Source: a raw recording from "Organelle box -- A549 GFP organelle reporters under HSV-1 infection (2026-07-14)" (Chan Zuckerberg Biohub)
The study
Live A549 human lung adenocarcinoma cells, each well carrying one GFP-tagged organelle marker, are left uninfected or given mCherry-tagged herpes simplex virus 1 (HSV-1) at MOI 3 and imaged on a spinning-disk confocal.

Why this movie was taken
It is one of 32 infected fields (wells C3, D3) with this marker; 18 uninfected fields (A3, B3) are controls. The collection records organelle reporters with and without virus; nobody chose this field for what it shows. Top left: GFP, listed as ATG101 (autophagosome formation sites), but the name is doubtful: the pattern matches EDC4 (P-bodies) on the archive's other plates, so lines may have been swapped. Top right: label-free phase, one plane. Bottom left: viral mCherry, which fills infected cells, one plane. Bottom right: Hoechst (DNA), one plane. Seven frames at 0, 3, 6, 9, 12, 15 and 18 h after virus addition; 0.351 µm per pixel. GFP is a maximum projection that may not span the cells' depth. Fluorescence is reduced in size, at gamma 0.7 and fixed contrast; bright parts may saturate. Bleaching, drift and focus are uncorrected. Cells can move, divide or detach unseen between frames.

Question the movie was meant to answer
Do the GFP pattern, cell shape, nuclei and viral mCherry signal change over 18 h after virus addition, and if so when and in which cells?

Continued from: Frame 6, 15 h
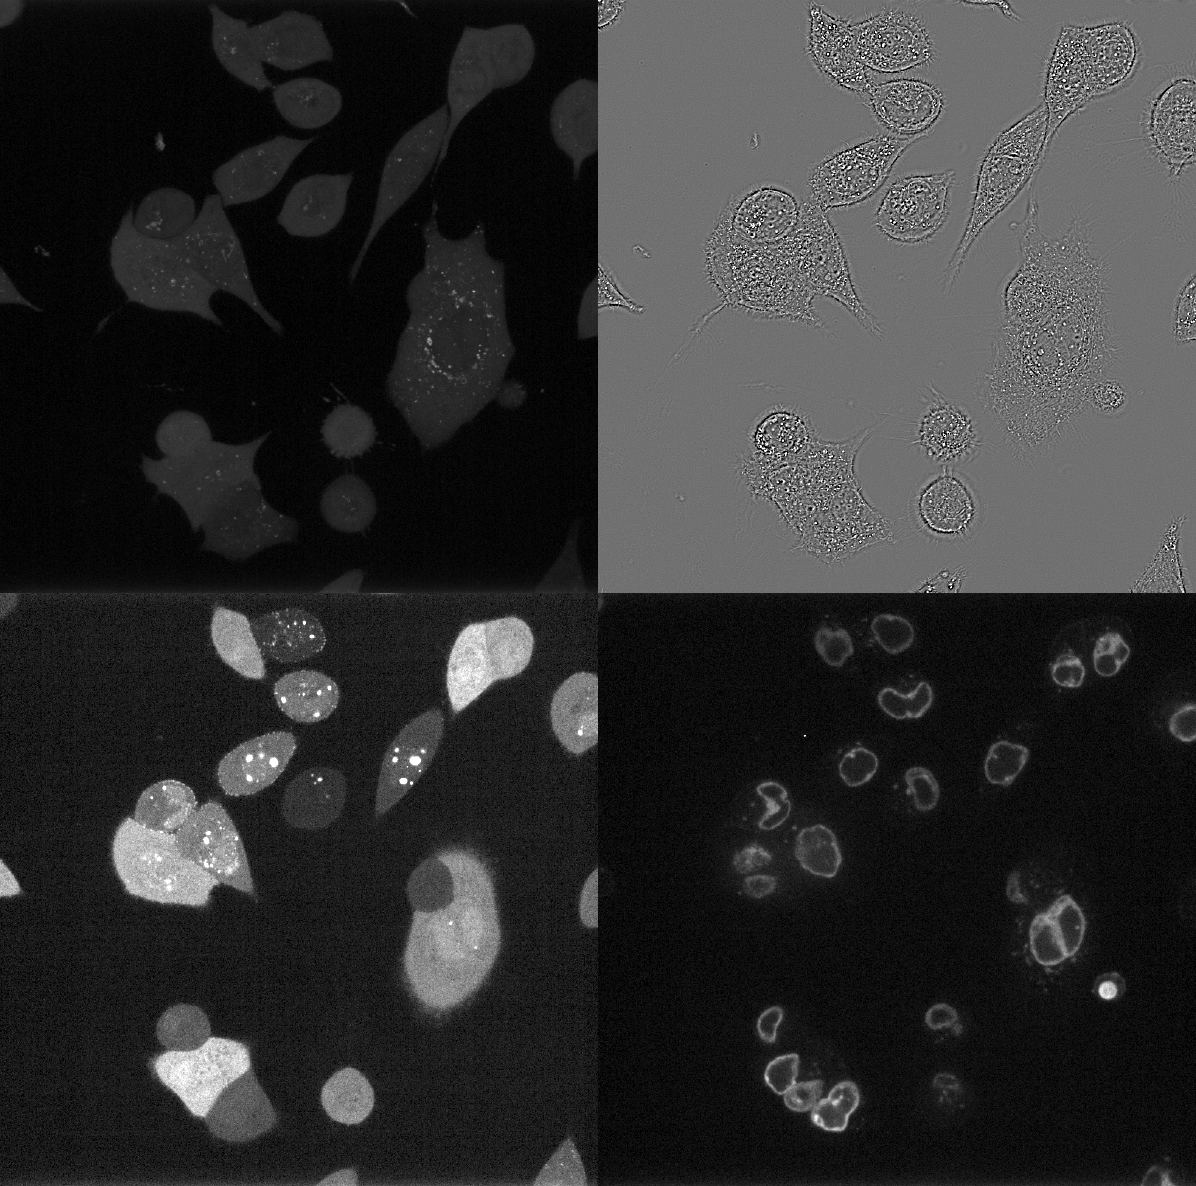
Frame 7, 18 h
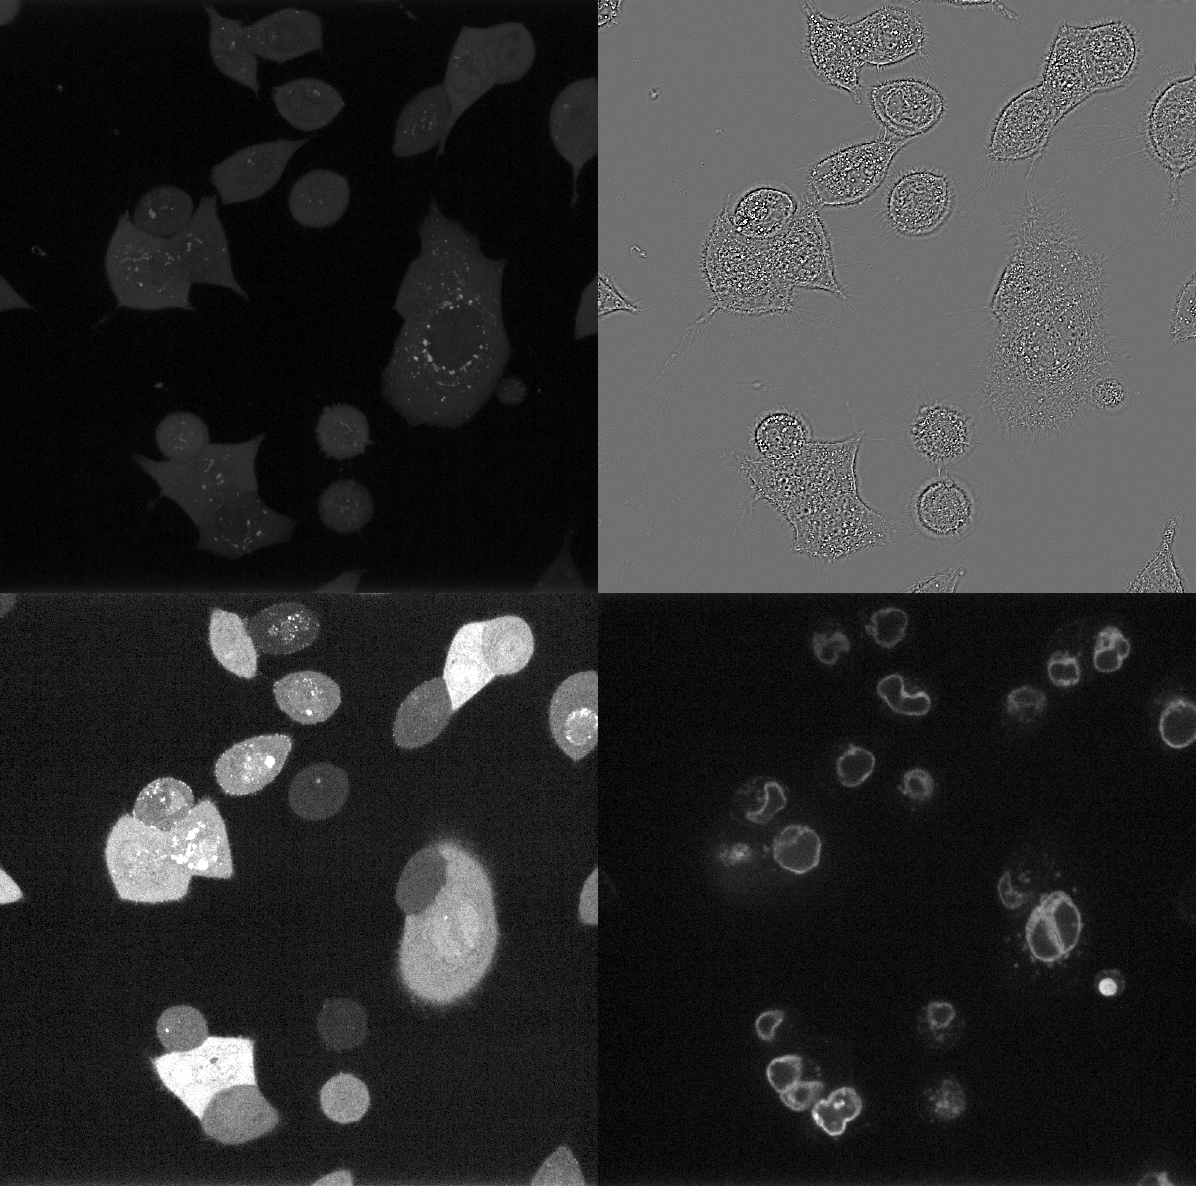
Infection is now reaching the last holdouts. The lower cell that collapsed by 15 h now carries faint mCherry, so its rounding and rimmed nucleus came before clear reporter, which favours early infection over stress alone.

Nuclear foci can be transient. The central spindle cell has retracted into an oval, and its large foci have given way to diffuse mCherry with fine edge puncta. Foci may therefore dissolve or release their contents, so diffuse signal can follow foci as well as precede them. Its blurred nucleus means the imaged plane may simply miss them. By contrast, the tapered neighbour's foci have grown and crowded together, and the right-edge cell has gathered mCherry in a ring near its nuclear rim.

GFP puncta have brightened and clumped in the lower-left cells and remain dense around the binucleate cell's nuclei. The spindle cell shows more separate puncta, but their total signal has not risen, so its retraction may simply have gathered them. Puncta thus grow late in some infected cells, perhaps through stalled RNA turnover (EDC4) or autophagy (ATG101), though a focus shift could contribute. Diffuse GFP has meanwhile fallen by about a third since 0 h, against 4% up to 11% down in uninfected fields, which suggests that infection limits its replacement. Most infected cells remain intact, with sharp borders and no clear fusion.

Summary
HSV-1 delivers its DNA to the nucleus, expresses its genes there in sequence, and remodels the nucleus and cell as progeny assemble. These A549 cells start spread and without mCherry (0 h). By 3 h many contract and detach from neighbours, before any reporter is visible, and by 6 h cells cover about half their starting area, while uninfected fields keep spreading. Faint mCherry appears in some cells at 6 h, with nuclear specks in two, and rises sharply by 9 h, when most positive nuclei have Hoechst rims and dark interiors, consistent with replication compartments pushing chromatin outward. Late starters follow: the tapered neighbour from 9–12 h, the central spindle cell, two lower-left cells and others by 12 h, and a collapsed cell by 18 h. In several cells fine mCherry speckles coarsen into large foci between 9 and 15 h, probably as replication or assembly sites merge; the spindle cell loses its foci by 18 h. Adjoining cells keep sharp borders, so no fusion is evident. Most remain intact, and neither particle release nor death by lysis was shown.

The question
Yes for mCherry, nuclei and shape; only partly for GFP. Viral mCherry changes cell by cell (from 6 h, with new cells at 9, 12 and 18 h). Nuclear rims appear in a few cells by 6 h and in most by 9 h, and are almost absent from three uninfected fields; nuclei are also smaller in the imaged plane. Cell area falls about 20% by 3 h and 47% by 6 h here, and falls by 6 h in two other infected fields, while the uninfected fields expand. Yet the upper-right pair and a lower-left cell re-spread by 9 h, so rounding does not mark infection cell by cell. The early loss of GFP puncta (0–3 h) also occurs in uninfected cells and is not a viral effect. Later, puncta brighten around the binucleate cell's nuclei (9–18 h) and in the lower-left cells (18 h), with height and focus as possible confounders. Diffuse GFP falls by about a third over 18 h, against 4% up to 11% down in uninfected fields, so bleaching alone is an unlikely cause. The marker's identity is unresolved.

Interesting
1. Cells contract before detectable mCherry, and some re-spread as it rises. Uninfected fields do not contract, so virus exposure is the likely cause; whether entry, virion proteins or the inoculum itself is responsible is uncertain. Compare mock inoculum and UV-inactivated virus, imaging every few minutes.

2. Some cells show nuclear mCherry foci, while others fill diffusely with no foci at any sampled time. The patterns overlap: the binucleate cell has a few foci (9–15 h) within a diffuse fill, and in another field of this well a cell with foci at 6 h fills diffusely later. Foci may be a brief stage, aggregates of a tagged viral protein (as described for some VP26 tags, PMC3432071), or the stock may mix viruses whose mCherry stays on a viral protein with ones that release it. I am confident of the patterns, not of the explanation. Plaque-purify and sequence the stock, blot for free mCherry, and co-stain ICP8 and capsid protein.

3. Small Hoechst-positive specks surround some nuclei, including the binucleate cell's from 3 h and several at 0 h. Uninfected cells have them too, from 0 h, so viral DNA is not needed to explain them. They could be mitochondrial DNA, mycoplasma or debris. Test with mycoplasma PCR and mitochondrial co-staining.

